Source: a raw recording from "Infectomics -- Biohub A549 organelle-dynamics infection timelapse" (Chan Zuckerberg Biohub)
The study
Live A549 human lung adenocarcinoma cells carrying a fluorescent organelle reporter and a viral-infection sensor are imaged over time on Mantis, a label-free and light-sheet microscope, to follow organelles with and without flavivirus infection. With this marker, nine uninfected fields (well A1) and nine Zika virus fields, MOI 5 (well B1), were filmed.

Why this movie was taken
It is one uninfected control field; no virus or vehicle was added. Top: light-sheet fluorescence, green = SEC61B (endoplasmic reticulum), magenta = mCherry infection sensor. From general knowledge, such sensors are anchored in the endoplasmic reticulum and move into the nucleus when viral protease cuts them. Bottom: label-free phase, same field, one plane. 55 frames, 30 min apart, 3 to 30 h after the plate's other wells were infected (assuming the archive's time marks the first frame); 0.186 µm per pixel. Frames 1, 25 and 39 are empty and black. The fluorescence projection may not span the cells' depth; it is shown at gamma 0.7 with fixed contrast, and bright parts can saturate. Bleaching, drift and focus are uncorrected. Fields of a well may overlap. Nobody chose this field for what it shows.

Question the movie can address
Without virus, how do cell shape and number, the endoplasmic reticulum signal and the sensor's brightness and location behave over about 27 h?

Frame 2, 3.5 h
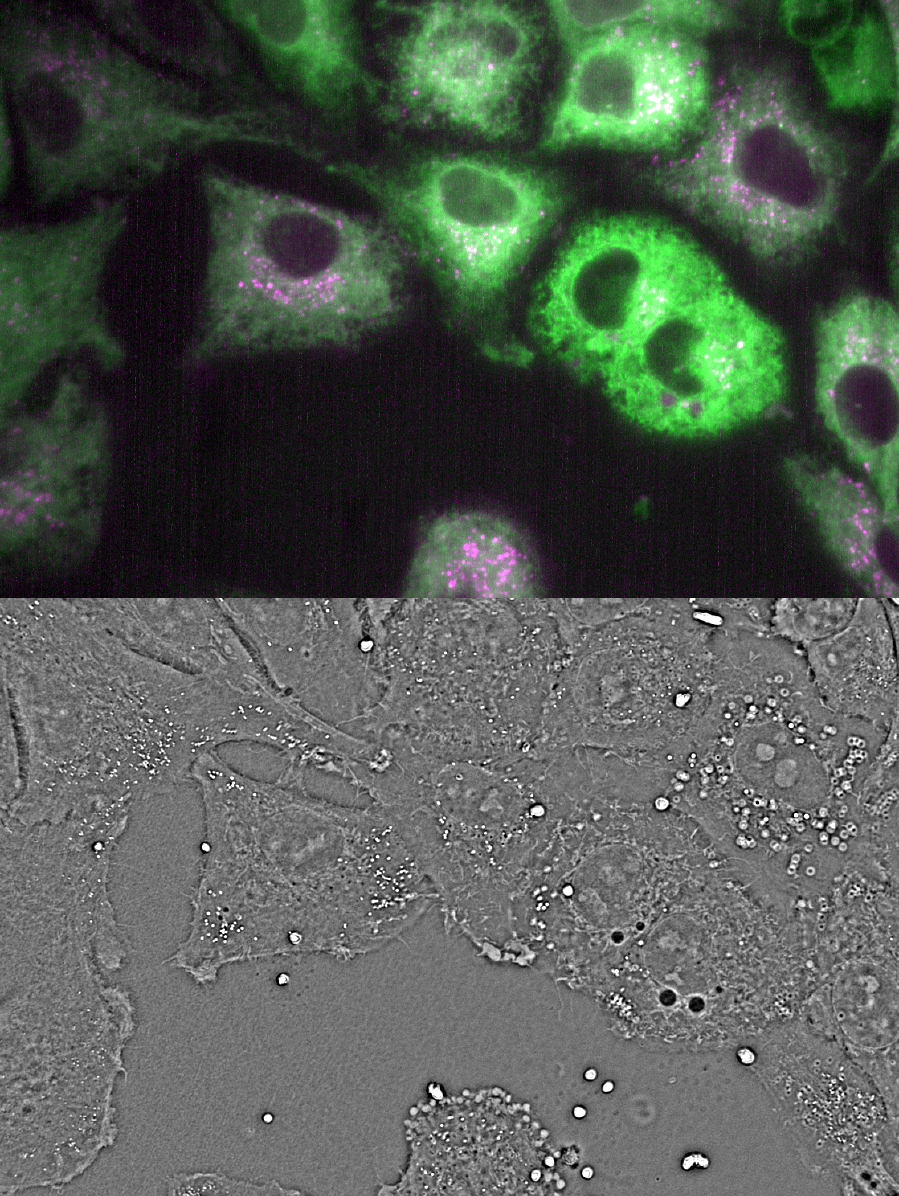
These A549 cells, a spread epithelial tumour line, carry SEC61B, a translocon subunit that marks the endoplasmic reticulum (ER), where secretory and membrane proteins are made. Flaviviruses remodel this membrane to replicate, and their protease would free the mCherry sensor to enter nuclei. With no virus here, the field tests how much cells, ER and sensor change on their own over about 27 h.

At 3.5 h the cells look attached and viable, lying in a loose sheet around open substrate into which they could spread. The ER forms a mesh, densest around the nucleus and thinning outward. SEC61B level varies greatly between neighbours, probably reflecting uneven reporter expression. The brightest ER surrounds two nuclei, in either one binucleate cell or two tightly apposed cells, and is excluded from round bodies that look like low-index vacuoles in phase.

The sensor is mostly in puncta beside the nuclei, which stay comparatively dark, so there is no sign of cleavage. Such puncta are not the expected ER pattern; they are probably mCherry persisting in lysosomes, though autofluorescence is possible. One cell is packed with ring-like vesicles and another, at the gap, has a beaded, blebby margin, so even uninfected cells start out in varied condition.

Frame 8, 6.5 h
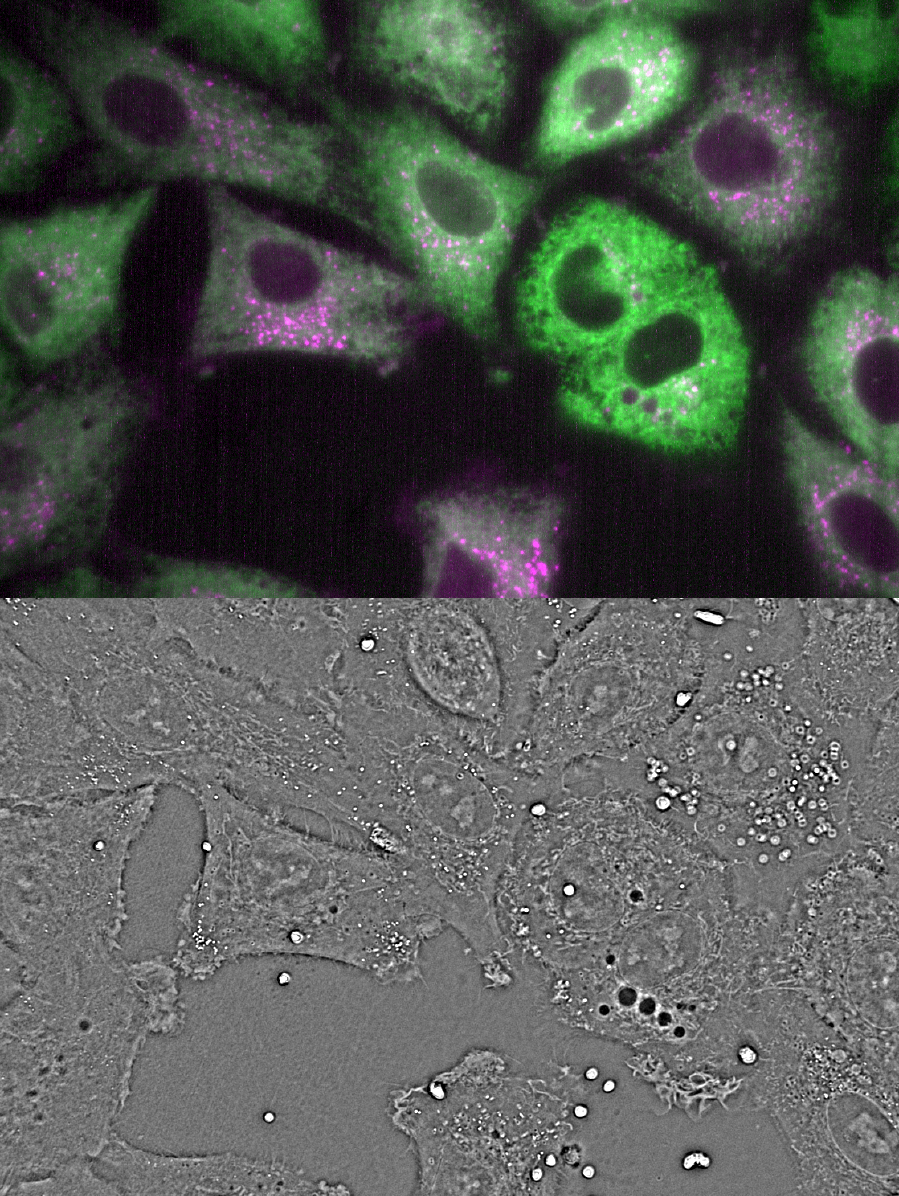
These uninfected cells are actively reshaping the sheet, although the open substrate persists. The blebby gap-edge cell replaces its rounded margin with a broad, ruffled lamella, which suggests a switch from blebbing to protrusion, probably actin-driven. Faint mCherry extends into this margin beyond the SEC61B-rich ER, as expected where thin lamellae advance ahead of the ER. The elongated cell near the far end of the gap slides along its neighbours, its nucleus ending almost 20 µm further on, with all of that advance made by 5.0 h.

The brightest ER looks continuous around both nuclei, but phase shows a thin boundary running between them, clearest at 5.0-5.5 h. This favours two tightly apposed cells, whose ER merges optically, over one binucleate cell. The low-index vacuoles below the lower nucleus increase from two prominent ones to a row of four or five, perhaps by swelling of endocytic compartments.

Puncta in the triangular cell gather into a brighter cluster beside the nucleus, consistent with lysosomal clustering. Nuclei show only a weak haze, with no clear sensor entry. One cell higher in the sheet now has a sharply outlined oval form in phase; early rounding is possible, but no division is visible.

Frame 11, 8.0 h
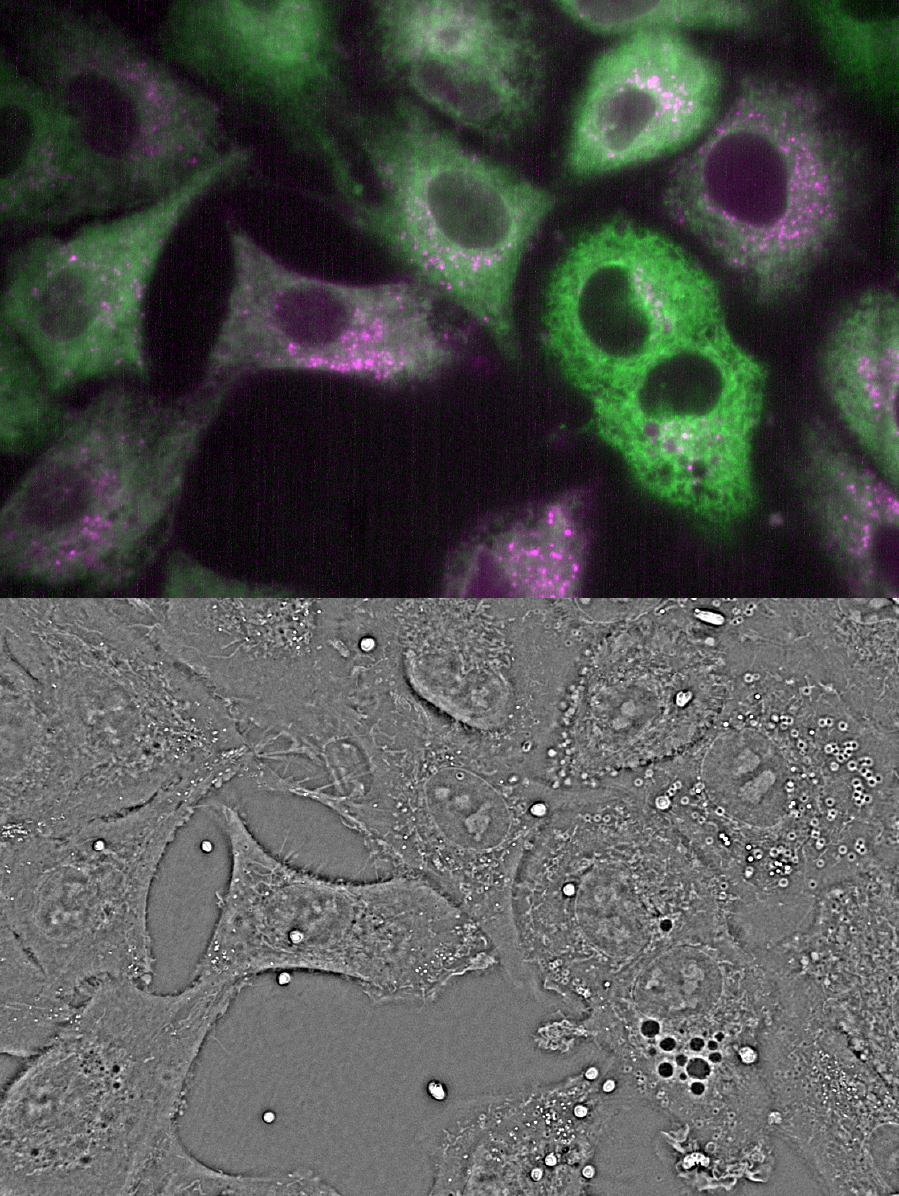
The lower cell of the SEC61B-bright pair is polarising toward the open substrate, while its ER still merges with its neighbour's where the two touch. By 7.5 h it has tapered, and by 8.0 h its ER fills a broad tongue beyond its nucleus. Its low-index vacuoles grow from about five to nine or ten, just behind a margin that ruffles repeatedly. Fluid-filled bodies there suggest macropinocytosis, in which ruffles fold over and engulf medium, though swelling of existing endosomes is not excluded.

Nearby contacts are giving way. The elongated cell withdraws, and the slit beside the triangular cell widens steadily into a second opening crossed by fine retraction fibres. The triangular cell's edges bow inward between its anchored corners, probably under actomyosin tension. Meanwhile the neighbour across the gap spreads to meet its lower corner, so the sheet is rearranging more than closing.

The oval cell keeps an interphase nucleus, arguing against mitotic rounding. Sensor puncta remain cytoplasmic, with no new nuclear accumulation.

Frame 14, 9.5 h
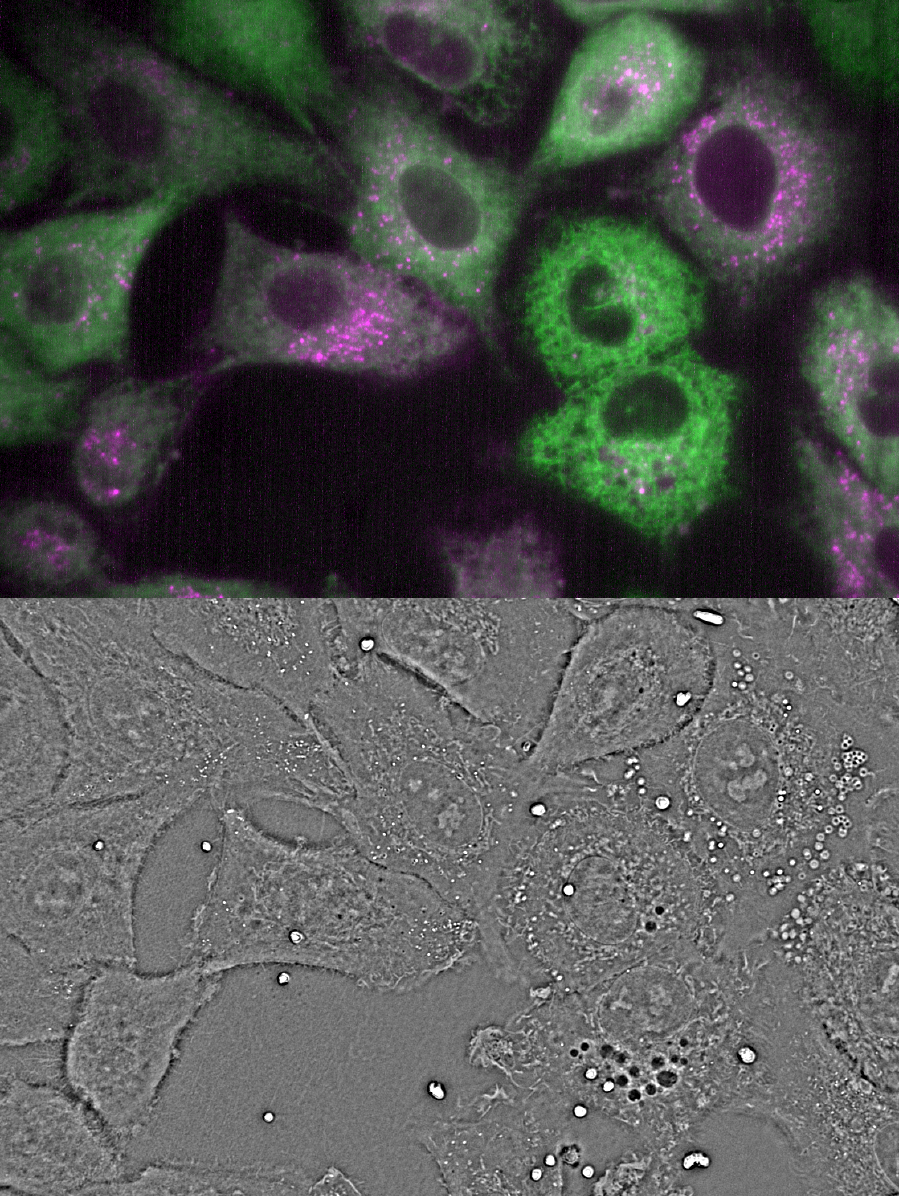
A cell beside the gap divides in this interval. It is still broadly spread at 8.5 h. By 9.0 h it has drawn in to a compact, smooth-edged body tethered to the triangular cell by retraction fibres, its nuclear outline replaced by irregular ER-poor zones with sensor puncta crowded between them. By 9.5 h two smaller cells occupy its place, each with its own central puncta. One hour suits mitosis, although no clear chromosome plate or cleavage furrow was caught.

The two SEC61B-bright cells, probably sisters, begin to part: from 9.0 h a waist deepens and a thin seam separates their ER. The lower cell abandons its downward tongue and protrudes into the gap, where ruffling now concentrates, while its vacuoles become more numerous and mostly smaller. An ER strand crosses the upper nucleus, probably within a nuclear-envelope fold.

The upper opening shrinks as bordering cells spread. Sensor still shows no clear nuclear entry.

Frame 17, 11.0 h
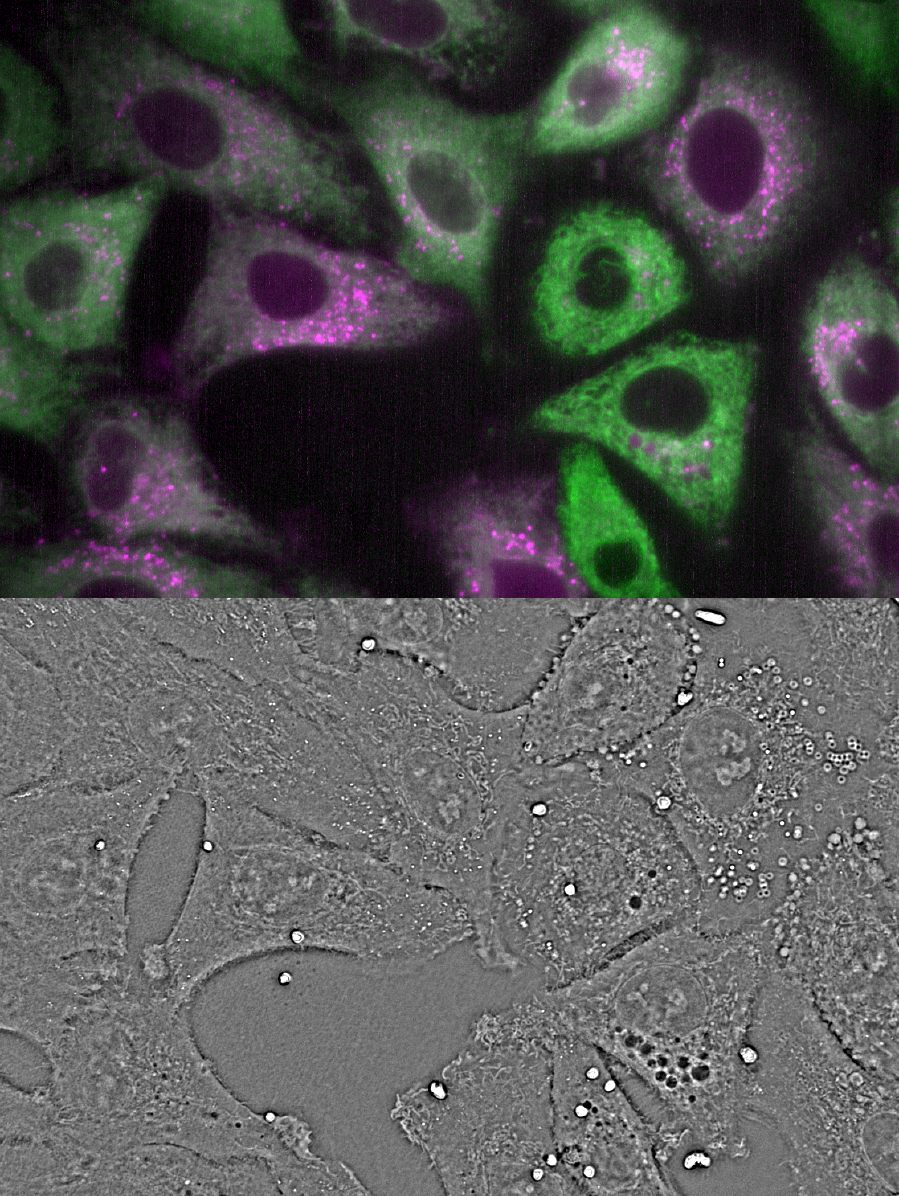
The SEC61B-bright pair separates fully: their ER is still touching at 10.0 h, the contact thins by 10.5 h, and a clear cleft runs between them at 11.0 h. The lower cell becomes a tense triangle with incurved edges, probably held at its corners, as a third ER-bright cell wedges in beside it. The upper cell's ER contracts while phase still shows a wider, thin margin around it. Its intranuclear ER strands persist but change orientation, favouring a mobile nuclear-envelope fold. By 11.0 h a similar strand crosses the nucleus of a cell at the field edge, so such folds are not peculiar to one cell.

The lower cell's vacuoles remain, and some show faint mCherry, suggesting endolysosomes, although ER exclusion alone could unmask haze.

The compact daughter across the gap re-spreads by 10.0 h and later ruffles into the opening, recovering after division with a re-formed nucleus. Its sister stays visible at the field edge, with its own puncta at 10.0 h and a small nucleus at 10.5 h, before it can no longer be followed.

Several nuclei look more mCherry-tinted and sharper-edged, probably partly a focus change; none clearly outshines its cytoplasm, so cleavage is not supported.

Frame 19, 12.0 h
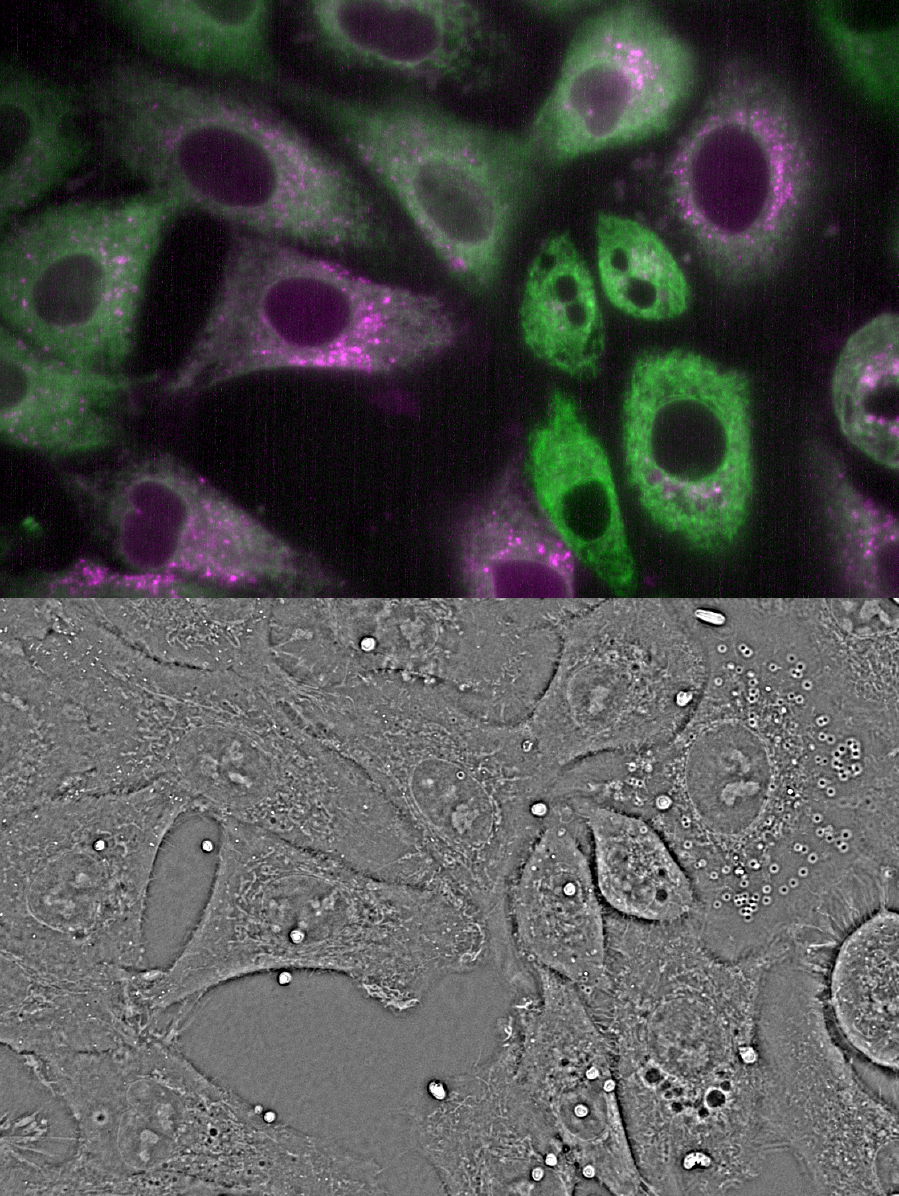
The upper SEC61B-bright cell divides, so this uninfected culture is proliferating. At 11.5 h it has rounded up, anchored by radiating retraction fibres. Its ER is wrapped into curved layers around a slit-like zone, probably a metaphase plate seen edge-on, since mitotic ER is packed outside an exclusion zone around the spindle (PMC9066052). By 12.0 h two smaller cells lie side by side. One is already flattening, while the other keeps a thicker, refractile edge. Each daughter's ER already encloses two main clear zones. They do not match the low-index bodies in phase, so they are probably re-forming nuclei split into lobes rather than vacuoles.

The ER contraction noted at 11.0 h now looks like preparation for mitosis. A second cell, the one at the field edge with an intranuclear strand, goes from spread at 11.5 h to round at 12.0 h with layered ER and retraction fibres, probably also entering mitosis; sensor puncta surround its central clear zone.

The lower ER-bright cell loses its pointed corner, and the triangular cell ruffles into the gap. Sensor still shows no convincing nuclear accumulation.

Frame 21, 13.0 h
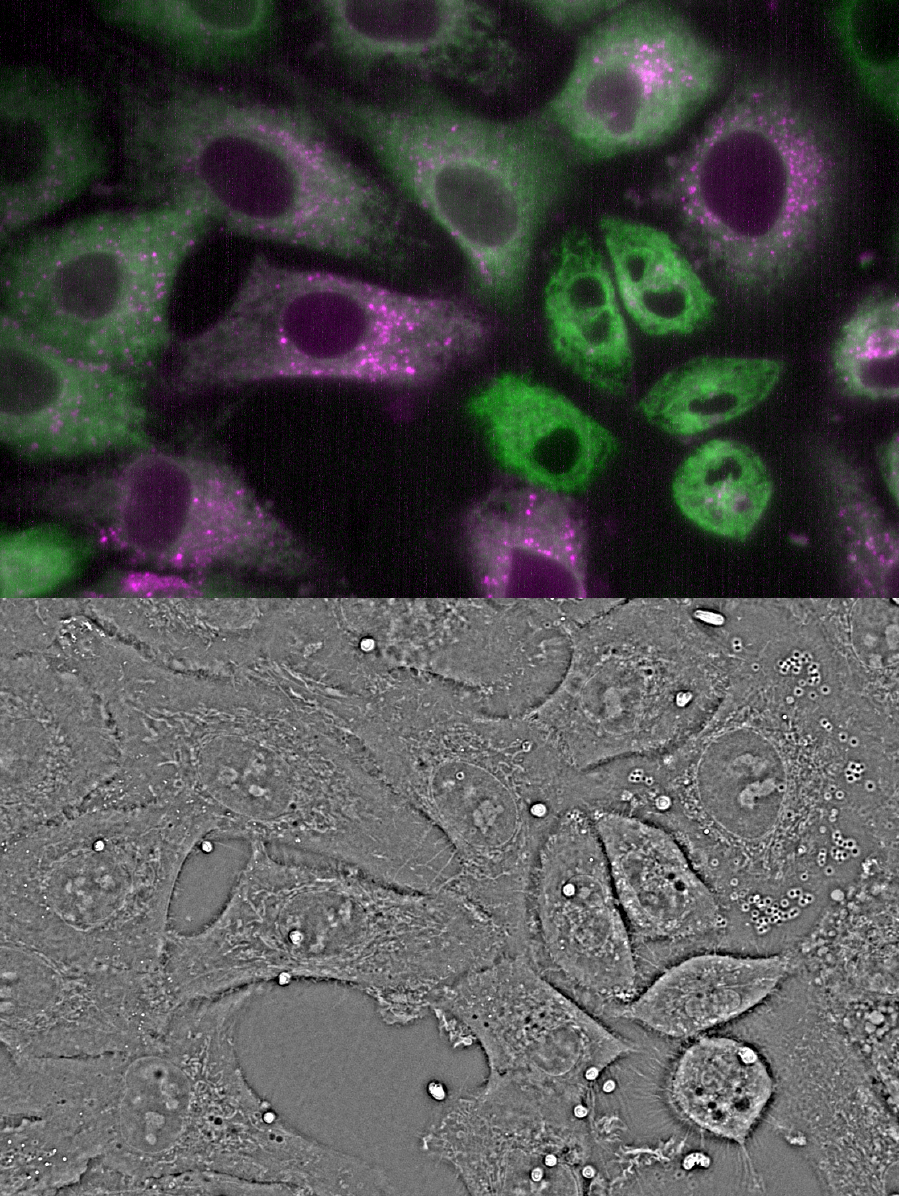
The vacuole-bearing SEC61B-bright cell divides about an hour after its presumed sister, as expected if sister cells keep similar cycle timing. It is still spread with an intact nucleus at 12.0 h. By 12.5 h it is round, ringed by retraction fibres, with layered ER around a slit-like clear zone, probably a metaphase plate. By 13.0 h it is two cells. One flattens into a spindle shape, while the other stays rounder and holds most of the visible low-index bodies, suggesting that vacuoles were shared unequally.

In the first pair of daughters, the paired ER-free lobes enlarge over the hour while ER still runs between them, as expected of nuclei that are re-expanding but lobed. This ER recalls the mother's nuclear fold. The edge cell has also probably divided, with two smaller ER-bounded cells now there.

The third ER-bright cell uses the freed space, broadening and ruffling into the gap. Sensor puncta remain extranuclear, with no sign of cleavage.

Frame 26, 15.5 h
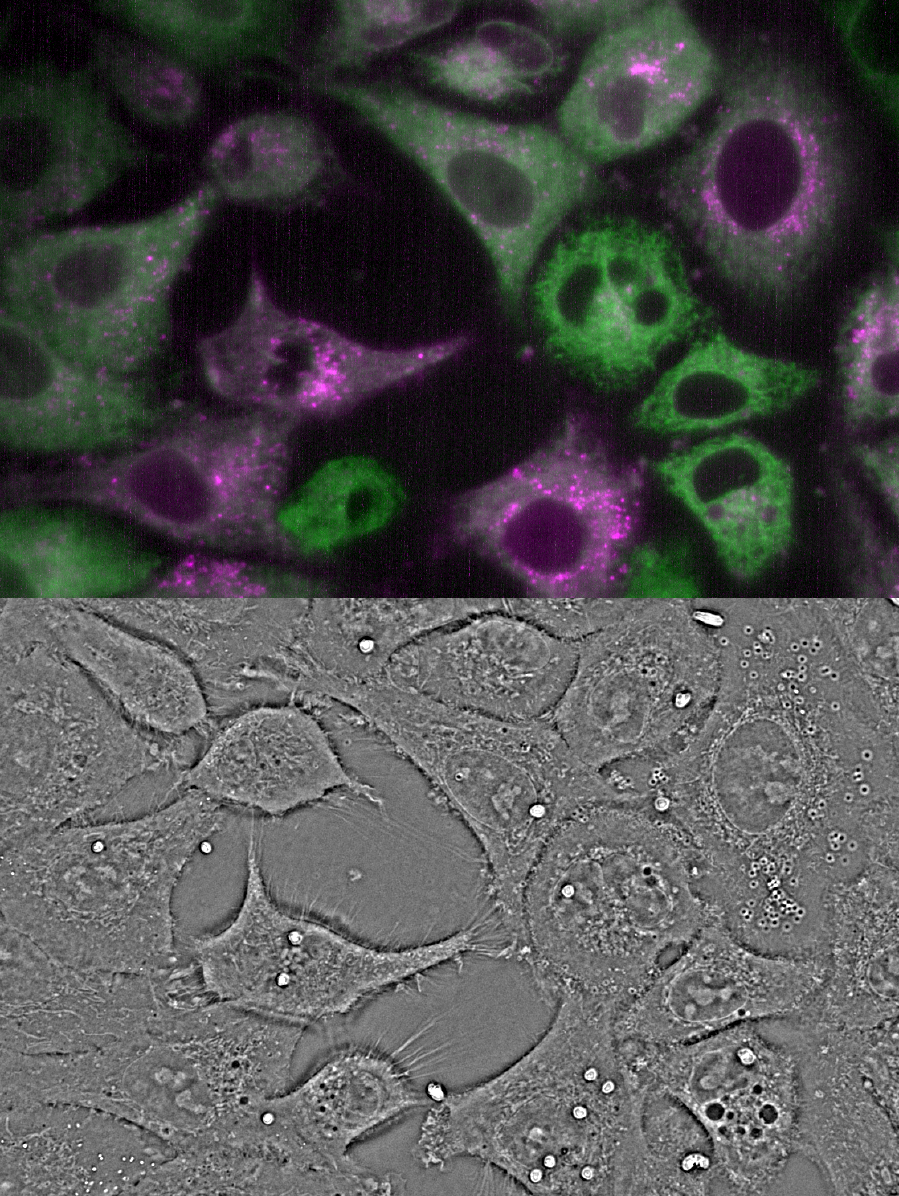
The first SEC61B-bright pair apparently fails cytokinesis. Their cleft persists at 13.5 h, but by 14.0 h their ER is continuous and no boundary remains in phase. By 15.5 h they form one round, flat cell with several nuclei or lobes around central ER and puncta. Furrow regression, perhaps through a persisting bridge, fits better than overlap, so the 12.0 h division was incomplete. The second pair stays separate, with clearer nuclei, and one daughter keeps the large vacuoles.

A cell at the upper field edge rounds, then forms two cells by 14.5 h. The large cell above the triangular one, the elongated cell that slid along the gap earlier, has probably divided too, since two smaller puncta-bearing cells replace it by 15.5 h and leave a wide opening. The triangular cell contracts onto thin arms as its smooth nucleus gives way to a ragged, dark zone, possibly prometaphase.

The third ER-bright cell crosses the gap behind a ruffling front, trailing retraction fibres, its nucleus moving nearly 40 µm in 2.5 h. Sensor cleavage remains unsupported.

